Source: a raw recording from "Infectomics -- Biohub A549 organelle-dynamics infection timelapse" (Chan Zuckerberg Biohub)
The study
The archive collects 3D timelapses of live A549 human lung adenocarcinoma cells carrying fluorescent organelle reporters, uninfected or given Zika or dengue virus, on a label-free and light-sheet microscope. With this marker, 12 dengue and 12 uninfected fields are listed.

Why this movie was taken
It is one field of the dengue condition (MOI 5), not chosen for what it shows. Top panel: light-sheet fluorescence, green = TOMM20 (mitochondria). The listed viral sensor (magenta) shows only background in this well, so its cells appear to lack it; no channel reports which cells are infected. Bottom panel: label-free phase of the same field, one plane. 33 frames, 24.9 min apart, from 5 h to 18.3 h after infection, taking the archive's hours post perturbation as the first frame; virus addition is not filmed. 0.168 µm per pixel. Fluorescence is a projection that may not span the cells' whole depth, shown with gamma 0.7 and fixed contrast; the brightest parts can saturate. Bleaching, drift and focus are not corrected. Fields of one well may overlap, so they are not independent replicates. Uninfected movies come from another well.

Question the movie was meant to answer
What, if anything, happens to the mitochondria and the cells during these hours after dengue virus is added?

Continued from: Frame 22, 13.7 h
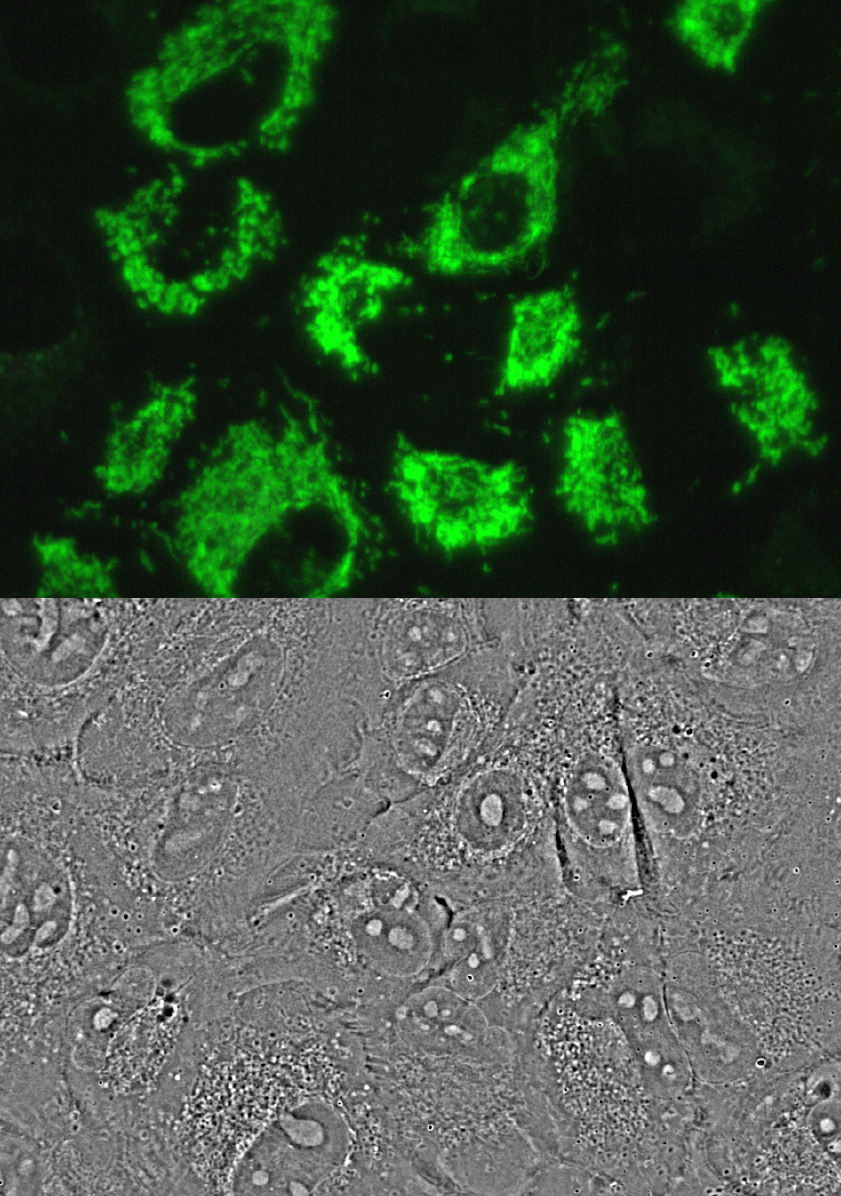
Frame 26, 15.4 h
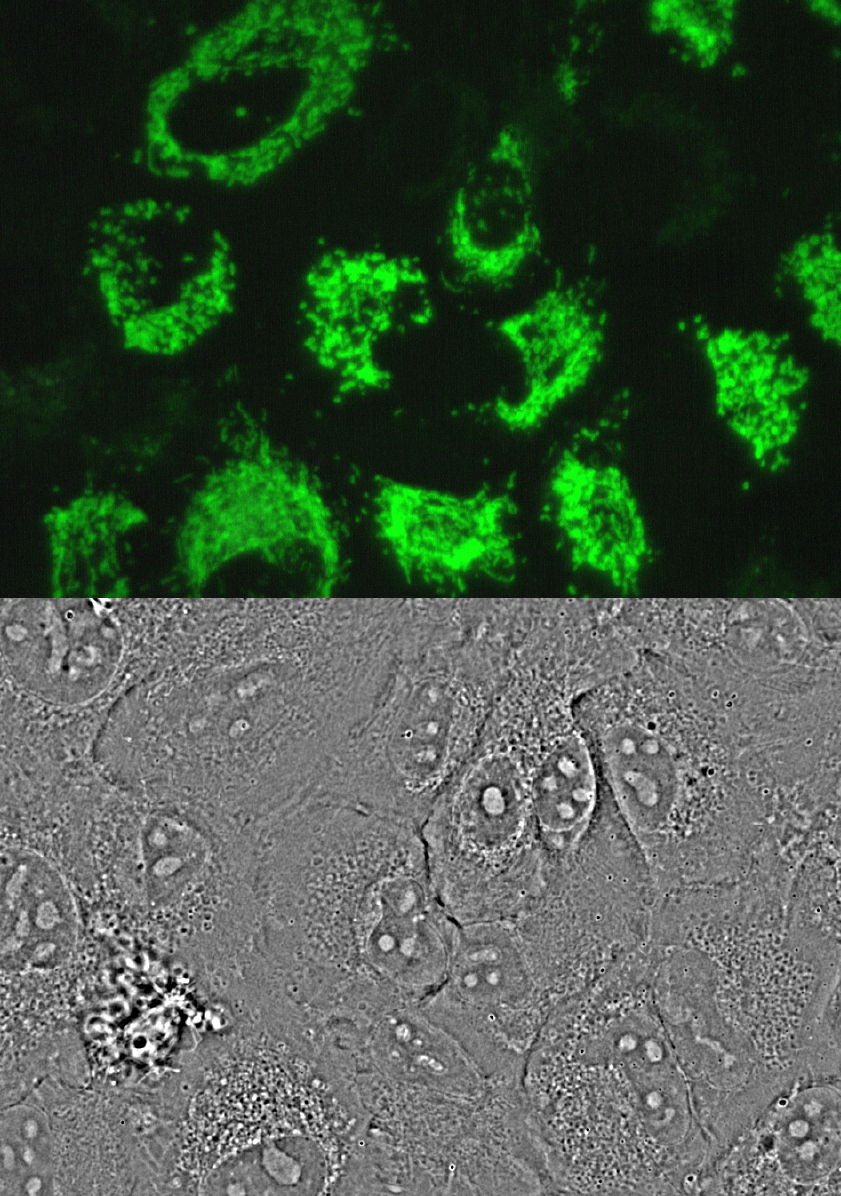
One cell at the lower left dies, the first clear death within the field. At 13.7 h it still has a nucleolus and a compact patch of mitochondria, although its nucleus is lobed around that patch and refractile vesicles lie beside it. By 14.1 h it has contracted into a heavily blebbed mass without a visible nucleus, yet it keeps roughly 70% of its TOMM20 signal in a broken-up patch. Most of that is gone by 14.6 h and nearly all by 15.4 h, and no daughters appear. Contraction and blebbing therefore come first and mitochondrial loss follows within about 25 minutes, which fits apoptosis, perhaps followed by membrane rupture. Mitochondrial breakdown or lifting out of the imaged depth could explain the TOMM20 loss. Dengue, light stress and spontaneous death all remain possible.

The neighbours survive and keep interphase nuclei. The vesicle-rich cell spreads, so its mitochondria resolve into many short pieces by 15.4 h; similar short pieces already fringed its dense cluster at 5.4–6.2 h, so spreading reveals them and new fragmentation is not shown. The spindle-shaped cell's ring thins into a cup beside its nucleus, and the TOMM20 signal around that nucleus has fallen to about a third of its 5 h level while the field as a whole has not faded. Reporter turnover, mitochondrial loss or a move out of the imaged depth could cause this. The cell next to it wraps a crescent around its own nucleus. Lower cells retain threads, so mitochondrial form still differs by cell.

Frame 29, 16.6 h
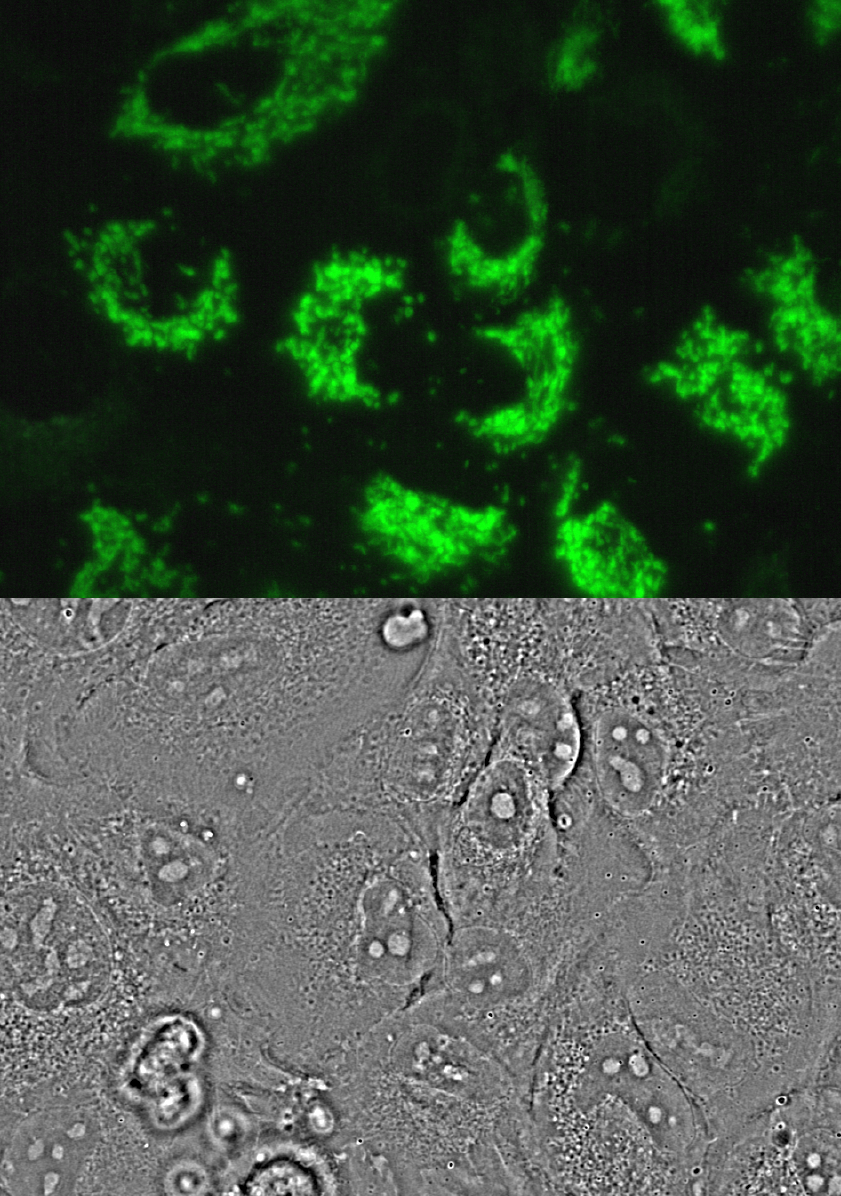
A second cell probably dies, directly beside the first, and it does so without visible mitochondrial fragmentation beforehand. At 15.4 h the large cell at the lower edge still has a nucleolus and long TOMM20-labelled threads, although its cytoplasm is unusually granular. By 15.8 h it has contracted with a refractile margin, its network packed into a small wedge. By 16.2 h it is a rounded, blebbed body with only a dim TOMM20 patch, and by 16.6 h no clear signal remains. Actomyosin contraction during apoptosis would fit. The field edge and possible lifting from the imaged depth leave some doubt, but no daughters appear. The first corpse condenses into a compact lobed remnant.

In contrast, the vesicle-rich cell and the left-hand ringed cell, whose short mitochondria are sharp at 16.2 h, both survive with their nucleoli intact, so short mitochondria do not predict imminent death here. The crescent-bearing neighbour keeps threads. Two adjacent deaths suggest a local or shared stress, possibly infection, but two cells cannot establish it.

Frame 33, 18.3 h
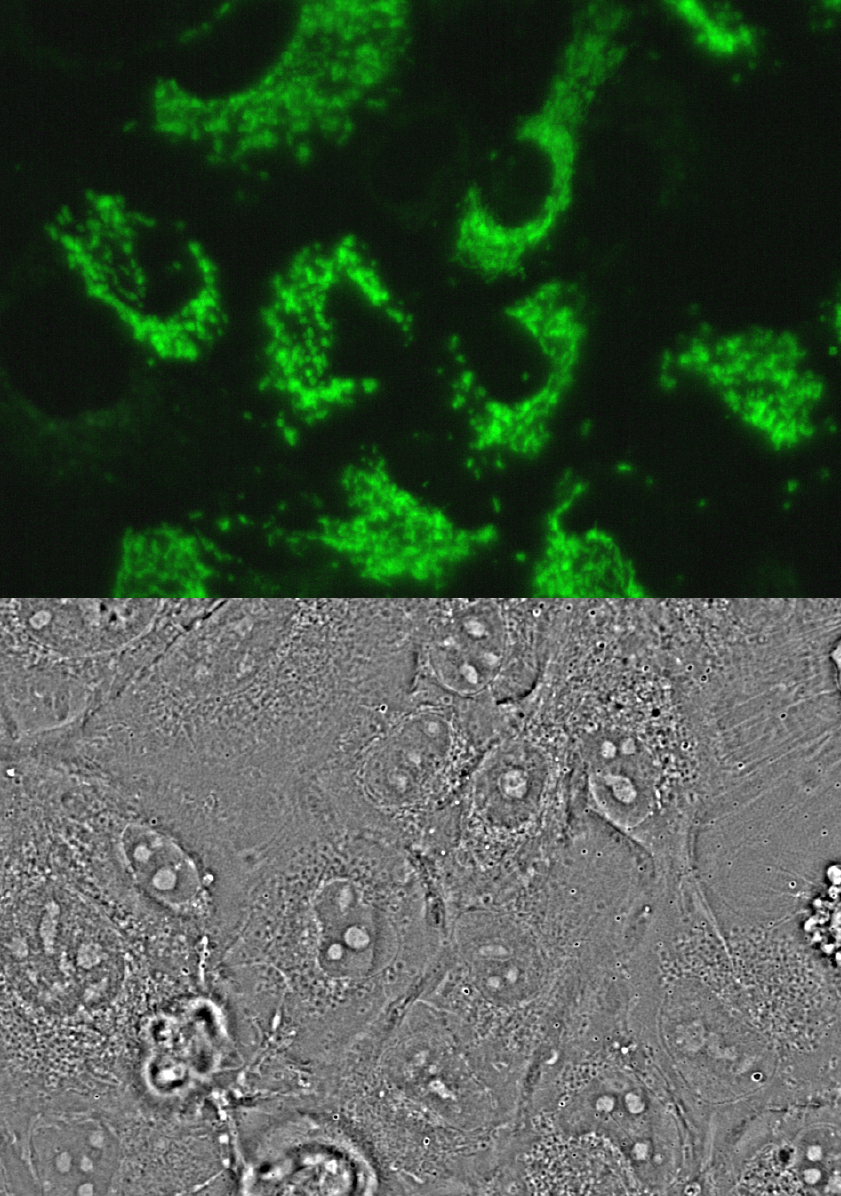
A third cell probably dies at the right edge as the movie ends, and the change takes less than 25 minutes. Through 17.9 h it keeps a dense network of TOMM20-labelled mitochondria, in a flat cell whose nucleus was visible at 17.1–17.5 h. At 18.3 h a tightly blebbed, refractile body lies there, with only a sliver of TOMM20 in view. Apoptotic contraction fits best, though the field edge could hide another outcome. This death is far from the first two, which weakens a purely local cause. The two corpses persist, now with beaded strands, probably retraction fibres or apoptotic protrusions.

The survivors stay dynamic. The spindle-shaped cell fills its process with long mitochondrial threads again as a low-TOMM20 neighbour's nucleus moves away. The left-hand ringed cell lays a few long threads along its nucleus from 17.5 h, so its shortening is neither complete nor clearly fixed. The vesicle-rich cell keeps short pieces around an intact nucleus.

Overall, these cells divide, migrate and remodel their mitochondria, with late deaths and shortening that is clear in some cells and absent in others. Late deaths could reflect dengue, but without an infection marker, stress or light remain possible.

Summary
A549 cells position their TOMM20-labelled mitochondria around the nucleus, probably by microtubule motors, and fusion and fission set mitochondrial length. At 5.0 h most cells are spread and intact, with mitochondria already differing between cells as threads, crescents and clusters. One labelled cell divides around 7.1–7.9 h, and both daughters inherit mitochondria and regain interphase nuclei and asymmetric networks by 9.2 h. A low-TOMM20 cell condenses its chromatin by 10.8 h and yields two respread daughters by 12.5 h. Meanwhile rings open and close, and the spindle-shaped cell repeatedly fills and empties its process, so these rearrangements are largely reversible.

Mitochondria become shorter on average, from about 2.2 µm before 8.5 h to about 1.75 µm after 15 h, most of the change falling before 12 h. The left-hand ringed cell shows it best, from about 3 to 2 µm by 13.7 h, though it has some long threads again from 17.5 h. One lower-left cell dies by 14.1 h, its neighbour probably dies between 15.8 and 16.6 h, and a right-edge cell probably dies by 18.3 h. Most cells survive with intact nuclei.

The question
The movie answers this partly. Mitochondria are continually repositioned, cells still divide (7.1–7.9 and 10.8–12.5 h), mitochondria shorten gradually, and deaths appear late (14.1–18.3 h). I see no uniform elongation, collapse or loss.

The shortening cannot be credited to dengue: three uninfected fields shorten by a similar amount (about 2.2–2.4 to 1.8–1.9 µm), so time in culture, crowding or illumination is the simpler explanation. Death separates the conditions better. Refractile bodies of dying cells build up late in this field and in two other fields of the same well, one of which already holds such a body at 5 h, but show no comparable build-up in the three uninfected fields, where the rounded cells I could follow were mostly dividing. This fits a harmful effect in the dengue well. It is not proof, because it compares one well with one well, fields may overlap, the uninfected fields have more open space, and no channel reports infection. Replicate wells and viral antigen staining are needed.

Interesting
1. The vesicle-rich cell loses its conspicuous round vesicles gradually, most by 12.5 h and nearly all by 15.4 h. If these are lipid droplets, they may be consumed; in other work dengue-induced autophagy depletes lipid-droplet triglycerides (PMC3185800). Its mitochondria are short throughout, so the loss is not tied to fragmentation. The loss is moderately convincing given focus changes, but the link is speculative. Lipid-droplet and lysosome dyes, with lipophagy or fatty-acid-oxidation inhibitors, would test it.

2. The spindle-shaped cell loses about two thirds of the TOMM20 signal around its nucleus between 5.0 and 15.4 h, recovering only slightly by 18.3 h, while the field as a whole does not fade. Bleaching alone is therefore unlikely. It could mean reporter turnover, mitophagy, or mitochondria leaving the imaged depth. I am fairly sure of the dimming, not its cause. A second mitochondrial marker, a mitophagy reporter and full-depth stacks would separate these.

3. In the first death, contraction and blebbing come first and most TOMM20 signal disappears within the next 25 minutes; its nucleus had become lobed in the preceding hour. The adjacent cell dies with threads still long. Whether the two deaths are linked is uncertain, and confidence is low. Caspase and membrane-permeability reporters, with spatial statistics across infected and uninfected wells, would discriminate.

